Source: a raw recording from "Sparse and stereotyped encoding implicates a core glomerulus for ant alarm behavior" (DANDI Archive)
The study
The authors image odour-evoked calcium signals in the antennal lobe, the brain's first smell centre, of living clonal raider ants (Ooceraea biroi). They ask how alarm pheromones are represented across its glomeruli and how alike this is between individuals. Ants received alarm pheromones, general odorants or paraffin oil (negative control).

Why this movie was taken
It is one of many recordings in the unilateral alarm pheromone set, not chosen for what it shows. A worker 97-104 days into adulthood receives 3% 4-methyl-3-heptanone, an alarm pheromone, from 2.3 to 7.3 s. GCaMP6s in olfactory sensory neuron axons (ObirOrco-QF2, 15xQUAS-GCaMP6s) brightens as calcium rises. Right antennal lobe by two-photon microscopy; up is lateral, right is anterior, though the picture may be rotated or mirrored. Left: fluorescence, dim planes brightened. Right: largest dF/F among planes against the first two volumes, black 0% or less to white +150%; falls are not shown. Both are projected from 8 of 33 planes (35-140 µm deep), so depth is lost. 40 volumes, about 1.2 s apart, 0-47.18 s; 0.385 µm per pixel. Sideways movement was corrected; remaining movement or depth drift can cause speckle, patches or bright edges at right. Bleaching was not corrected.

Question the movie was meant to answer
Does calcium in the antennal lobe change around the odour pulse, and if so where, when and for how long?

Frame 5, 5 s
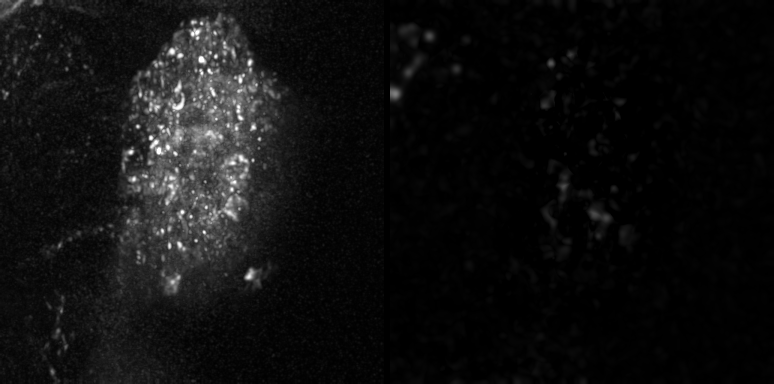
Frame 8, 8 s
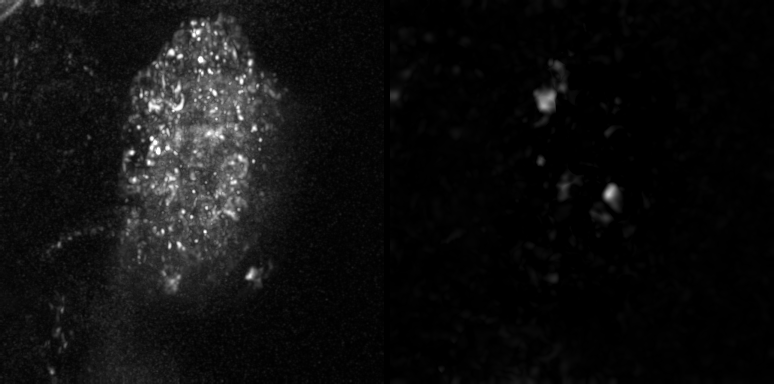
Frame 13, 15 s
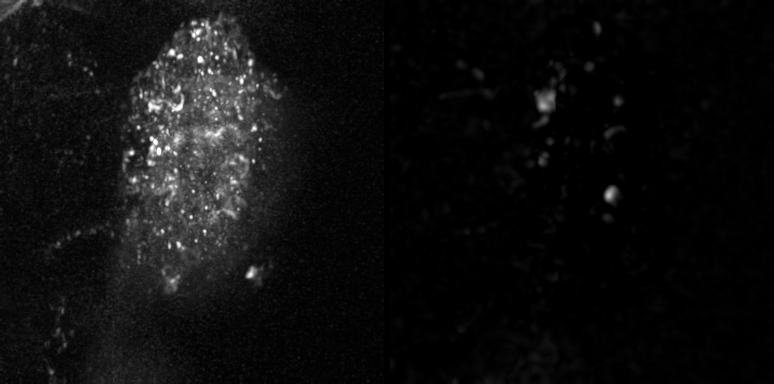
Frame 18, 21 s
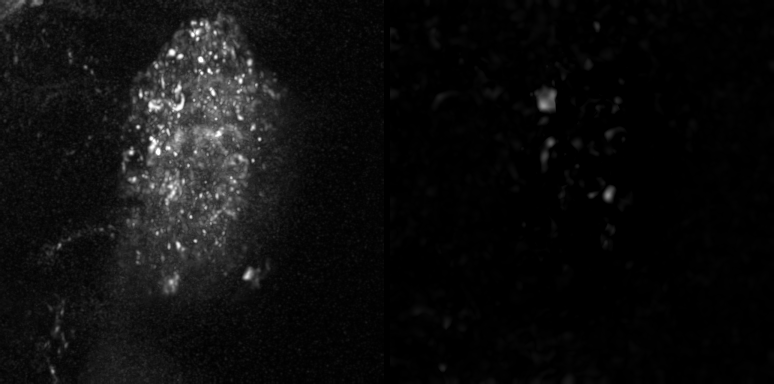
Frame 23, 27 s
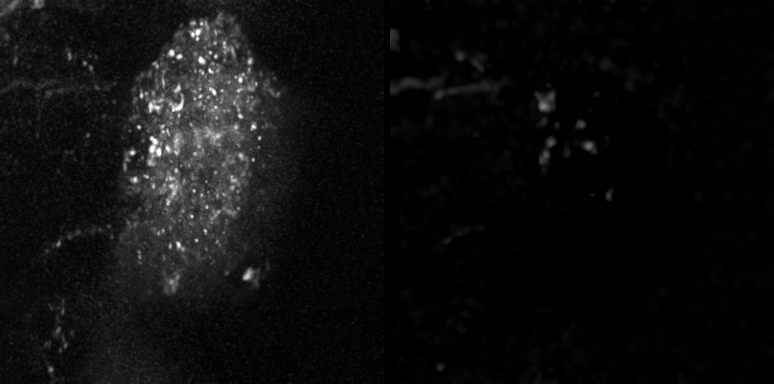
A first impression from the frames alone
One input zone far outlasts the odour pulse. The patch rises at 5-6 s and stays near peak to 15 s. It is still clear at 27 s, then remains as a faint broken patch or fragments to 47 s, with an irregular bright body visible in the raw lobe long after the pulse. GCaMP6s usually decays in a few seconds, so lingering pheromone, prolonged receptor firing or slow terminal calcium clearance is needed to explain it. Sustained input could hold an alarm signal after a brief release, though that function is a guess. Movement from about 30 s makes the late tail less certain than the part up to 27 s.

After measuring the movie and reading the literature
One ant: two alarm-odour input zones fade differently
In three of three recordings from one ant, a small group of smell-nerve endings stayed active for tens of seconds after a 5-second puff of alarm pheromone and faded more slowly than a second responding spot, but a second ant did not show this difference.

Three limits come first. Odour at the antenna was not measured, no paraffin-oil or general-odour movie could be opened, and the only other ant with a candidate pair of zones does not show the difference described below.
Calcium in the sensory axons of an antennal lobe normally reports how strongly the receptor neurons are driven. The first reader saw one patch of axons stay bright long after a 5-s puff of the alarm ketone 4-methyl-3-heptanone. That is confirmed. A glomerulus-sized patch beside a bright hook rises at 5-6 s, peaks near 11 s, and is at 57% of peak at 27 s and 24% at 45 s. It is visible in raw fluorescence. The hook is nearly steady, sideways residual is under a pixel, and bleaching pulls the trace down. None of 163 other lobe sites responded half as strongly at the odour-timed peak; three were as bright late, so brightness after 30 s alone is weak evidence.
A second zone across the lobe also outlasts the puff but is gone by 33 s in dF/F. In all three recordings of this ant the first zone lasts longer; at 45 s it keeps 39, 35 and 78% of its raw excess against 0, 6 and 6%. The 48% recording is the cleanest case. In the 3% repeat, drift is heavy and may have hurt the second zone more. One indicator and one pulse served both zones, so indicator decay alone does not explain the difference. The longer tail at 48% (one trial, against two at 3%) suggests odour or receptor occupancy.
In the second ant, a candidate for the first zone flickers with movement. In better-aligned frames it stood at 57% then 16% of its peak, and the second zone at 58% then 14%. The zones may not correspond between ants, but this gives no support for a general rule. Two further movies could not be judged.
The likeliest cause is lingering pheromone acting on receptors of differing sensitivity; the first zone also starts earlier in three of three recordings, although scan timing could add to that. Continued firing or slow calcium removal would look the same. The reader's list of causes is reasonable, the choice is untested, and a role in holding an alarm state is speculation. The pictures are maxima over 8 of 33 planes, which could mix depths but hardly place the same odour-timed body at one site three times.
The source paper was not accessible. The authors' follow-up, the nearest paper opened, plots alarm-glomerulus traces to frame 40 and notes slower decline for another odorant; fly sensory axons show stimulus-outlasting calcium. What is left is one ant's zone-to-zone difference.

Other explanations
(1) Firing intrinsic to A's neurons after the odour has gone (about 20%). For: zone-specific tail in one ant. Against: indistinguishable here from residual odour on a more sensitive receptor; not seen in the second ant.
(2) Slow calcium clearance or store release in A's terminals (about 15%). For: a store-dependent second component after 5-s odours is reported in Drosophila ORN terminals (PMC3226658). Against: slow indicator decay alone should slow A and B alike, and it did not.
(3) Depth drift, projection or display artefact (about 7% for the signal to 27 s; about 25% as a contributor after 30 s and to the exact A/B difference). For: late drift patches; tail shape match falls; in the 3% repeat lobe-wide speckle covers about 9% of pixels late and 15 of 152 null sites are as bright as A late; B's surround is less stable than A's in that movie (0.55 vs 0.80), so B could be lost partly by leaving focus. Against: at 48% both surrounds are stable (0.92 and 0.82) and 0 of 152 null sites match A late, yet A keeps 78% and B 6% of raw excess.
(4) Air-flow change or spontaneous activity (about 8%). For: no oil control opened. Against: onset within the pulse in 3 of 3 trials; oil-checked baseline is stated only for the companion study.

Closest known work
Nearest opened: PMC11265976. Same lab, line, method and ketone; sparse responding glomeruli with plotted traces; notes that 3-hexanone responses in PGb decline more slowly in old than young ants. Left as new: only the A-versus-B difference in persistence for the ketone, in one ant.
PMC5960692 (opened): Drosophila ORN axons show prolonged responses outlasting 10-s odours, with PID-checked near-rectangular pulses. Differs: species, odours, 20-s window; most glomeruli fell quickly to baseline.
PMC3226658 (opened): 5-s odours recruit a delayed calcium-store component in Drosophila ORN terminals; a short tail after odour. Differs: adaptation focus.
PMC11449909 and PMC9941220 (not opened; openings only): duration coding in moth pheromone receptor neurons; alarm pheromone of O. biroi.

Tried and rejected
Bleaching: lowers the trace. Sideways movement: residual under 1 px. Clipping: none in A in the main or 48% movies; 14% of A's pixels briefly in the 3% repeat; B clipped up to 32% at 48% and up to 64% in 16003287, which hides B's true peak and makes B look slower, not faster. Indicator decay alone: A and B differ. B late in the 3% repeat: dF/F climbs again from 17% to 34% at 39 s, but its shape match is near zero, so read as drift. B's raw excess of 37% at 33 s in the main movie is an outlier against 1% dF/F. Matching zones in 15992727 and 15992694: drift speckle over the lobe. Generalising to other ants: tested in 16003287 and not supported. Holding an alarm signal: no behaviour or downstream data.
Projection and excerpting: 8 of 33 planes are shown and dF/F is the maximum over planes, so a persistent patch could mix depths; the matching raw excess at the same site in three recordings makes this unlikely as the whole cause, but plane-by-plane data were not available.

